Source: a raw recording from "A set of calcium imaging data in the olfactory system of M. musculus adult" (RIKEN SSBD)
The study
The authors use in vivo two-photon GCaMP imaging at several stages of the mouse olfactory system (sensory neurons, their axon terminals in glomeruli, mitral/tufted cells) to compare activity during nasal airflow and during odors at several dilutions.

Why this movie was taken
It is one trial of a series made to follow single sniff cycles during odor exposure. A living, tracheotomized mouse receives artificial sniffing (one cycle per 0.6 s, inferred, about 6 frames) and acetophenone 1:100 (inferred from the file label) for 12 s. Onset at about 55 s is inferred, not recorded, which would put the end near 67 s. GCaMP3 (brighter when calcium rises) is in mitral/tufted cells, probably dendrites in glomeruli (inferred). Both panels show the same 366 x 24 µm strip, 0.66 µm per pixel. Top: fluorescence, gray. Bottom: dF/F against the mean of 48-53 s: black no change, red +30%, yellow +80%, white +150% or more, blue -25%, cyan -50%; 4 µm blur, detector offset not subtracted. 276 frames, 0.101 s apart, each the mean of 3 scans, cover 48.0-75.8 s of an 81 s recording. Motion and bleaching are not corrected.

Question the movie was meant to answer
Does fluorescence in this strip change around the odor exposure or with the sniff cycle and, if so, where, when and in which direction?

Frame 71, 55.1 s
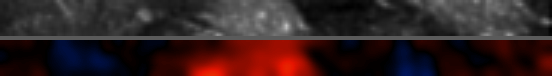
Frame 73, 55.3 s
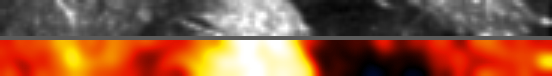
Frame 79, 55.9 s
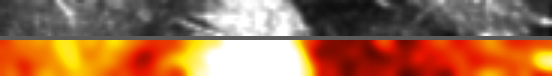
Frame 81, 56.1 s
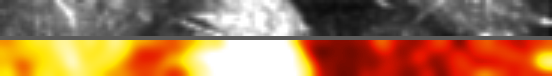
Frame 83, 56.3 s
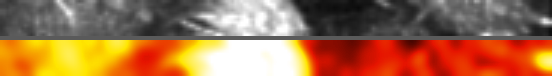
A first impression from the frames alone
The glomerulus driven hardest at odor onset becomes the most suppressed, during the odor and for over 8 s after it. Seen: GCaMP3 signal exceeds 150%, crosses baseline near 59.4 s while other structures stay excited, settles 20-25% below, and is still about 17% below at 75.8 s. The excited and suppressed areas share nearly the same borders, so one glomerulus probably reverses sign. Established: adaptation alone returns a signal to baseline; falling below it requires loss of resting calcium. Inference: receptor terminals driven very hard may fail (desensitization or depolarization block of axons), which would also remove tonic and airflow input, or strong firing may recruit lasting intraglomerular inhibition. The notes report the reversal in all four trials, which argues against lasting bleaching.

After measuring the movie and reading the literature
Strongly odor-driven glomerulus falls quiet during the odor
In all four trials from one mouse smelling strong acetophenone, one patch of bulb output dendrites that first lit up strongly faded within about four seconds to below its resting level and stayed low for about eight seconds after the odor, much as already published for the most sensitive glomerulus at other strong odors.

Tests that would name the cause (receptor terminals, dilution series, blank airflow, drugs) cannot be run on these files; what follows is one tuft of one field, in 4 of 4 trials.

In this strip of mouse olfactory bulb, one tuft of mitral/tufted dendrites answers acetophenone more strongly than its neighbors in absolute brightness, then reverses. Gray-panel fluorescence peaks at +278% at 55.9 s and crosses baseline at 59.4 s, then lies 28-41% below it from 60 to 72 s, recovering to -28% by the end. The color panel reads about -25 to -29% at the trough, close to the first reader's numbers. The other three trials cross zero at 59.0-59.7 s. In each trial no frame at 60.5-67 s or 68-74 s reaches even the lowest pre-odor frame, and every tuft pixel is below its own F0 during the odor.

The dip is a loss of activity. The tuft's shared fluctuation falls from about 10% of F0 to 1-2%, and still falls when scaled to the lower mean. Sniff-locked signal drops from 15% to about 1% while the right tuft holds 18-20%. GCaMP3 is weak at low calcium, so this is not proof of silence. Brightness returns before each next trial, shifts are sub-pixel and texture is largely kept. The display clips 15-19% of tuft pixels at the peak, which understates the peak but cannot make the dip. Averaging three scans cannot either. The excerpt starts at 48 s, so a baseline already raised by airflow is possible.

The title claims too much. A far-right spot rises over +200% and does not reverse; the right tuft, moderately excited, dips about 30% after odor; onset strength does not predict suppression pixel by pixel. Only suppression during the odor sets this tuft apart.

The best explanation, inferred, is failure of receptor-neuron input through depolarization block or deep adaptation, removing resting as well as odor drive. Inhibition within the bulb may contribute. Against it, sniff locking fades with the mean rather than stopping first, and no rebound is seen.

This is already in print. PMC11633753 reports the most sensitive glomerulus at strong odor briefly excited, then below baseline, with late rebound, the same in receptor terminals, unaffected by presynaptic inhibition blockers. PMC11908152 gives an inhibitory account of related concentration effects; PMC8059884 ties suppression to reduced glutamate. What is left is a per-sniff example with acetophenone, and a bright spot recovering first at 74.2-75.1 s in 4 of 4 trials. The source paper could not be found.

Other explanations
1. Strong intraglomerular or lateral inhibition. For: established circuits; PMC11908152 explains weaker output of sensitive glomeruli by inhibition; right tuft dips after odor. Against: near-complete loss of measured fluctuation for over 13 s; receptor-terminal data for a matching published case. Not tested here. About 30%, as main or joint cause.

2. Depolarization block of mitral/tufted cells themselves. For: very large onset. Against: should hold dendritic calcium up, whereas it falls below rest (inference). About 5%.

3. Bleaching or photodamage. Against: F0 is back before each next trial, partial recovery within trials, neighbors up during odor. Below 2%.

4. Focus or motion. Against: sub-pixel shifts, texture largely kept, neighbors up while the tuft is down. No z reference. Trial 10 after 74 s is less secure. Below 2%.

5. Blood absorption. Against: after odor the left tuft falls at most 13% and the round body at most 8%, and absorption would not remove fluctuation relative to local mean. It may add a few percent. Below 2% as main cause.

6. Raised baseline. A burst before odor would inflate F0; rejected, since the trough lies below the quietest pre-odor frame in 4 of 4 trials. The excerpt starts at 48 s of 81, so a baseline already raised by earlier airflow cannot be excluded; then the dip would be loss of airflow drive, which fits the same explanation.

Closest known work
Nearest: PMC11633753 (opened, passages read). Same: mouse mitral/tufted glomeruli, two-photon; the most sensitive glomerulus at strong odor is briefly excited, falls below baseline during the odor (adaptation index 1.15) and rebounds late, later with stronger odor; same adaptation in receptor terminals, unchanged by GABA-B/D2 block; attributed to depolarization block. Differs: ethyl tiglate and hexyl acetate, 3 s or 60 s stimuli, GCaMP6f, no artificial sniff in passages read. Left as new: only a per-sniff description with acetophenone, in one tuft.

PMC11908152 (opened, passages): mitral/tufted glomeruli in awake mice, acetophenone among odors; nearly half lose response at high concentration, more so if sensitive; explained by inhibition. Differs: concentration curves, not reversal in time.

PMC8059884 (opened, passages): biphasic and suppressive glomerular glutamate signals; mitral/tufted suppression mostly with reduced glutamate. Differs: no single strongly driven reversing glomerulus in passages read.

PMC8474650 (opened, passages): output adapts more than input; some glomeruli change polarity over repeated pulses. Differs: across pulses.

PMC5890244 (opened, passages): M72 sister cells, first sniff only.

PMC4585128 (not opened; abstract opening): compared glomerular responses before and after a 30 s odor; title attributes habituation to reduced peripheral input.

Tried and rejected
Repeated frames, drift and texture loss: insufficient. Baseline inflated by a spontaneous burst: rejected, 0 of 65 and 0 of 59 frames reach the pre-odor minimum in each trial. Onset size predicting suppression pixel by pixel: no (rho -0.15 and 0.00 inside; -0.05 and +0.37 outside; the overall -0.41 only restates that one tuft differs). Sniff locking stopping before the mean falls: no, they fade together. Post-odor suppression unique to this tuft: rejected, right tuft dips about 30%. Quieting after odor unique to this tuft: partly rejected; relative to local mean the left and right tufts also lose roughly 14-40% of their fluctuation, the tuft about 70-85%. Rebound above baseline: none by 75.8 s.

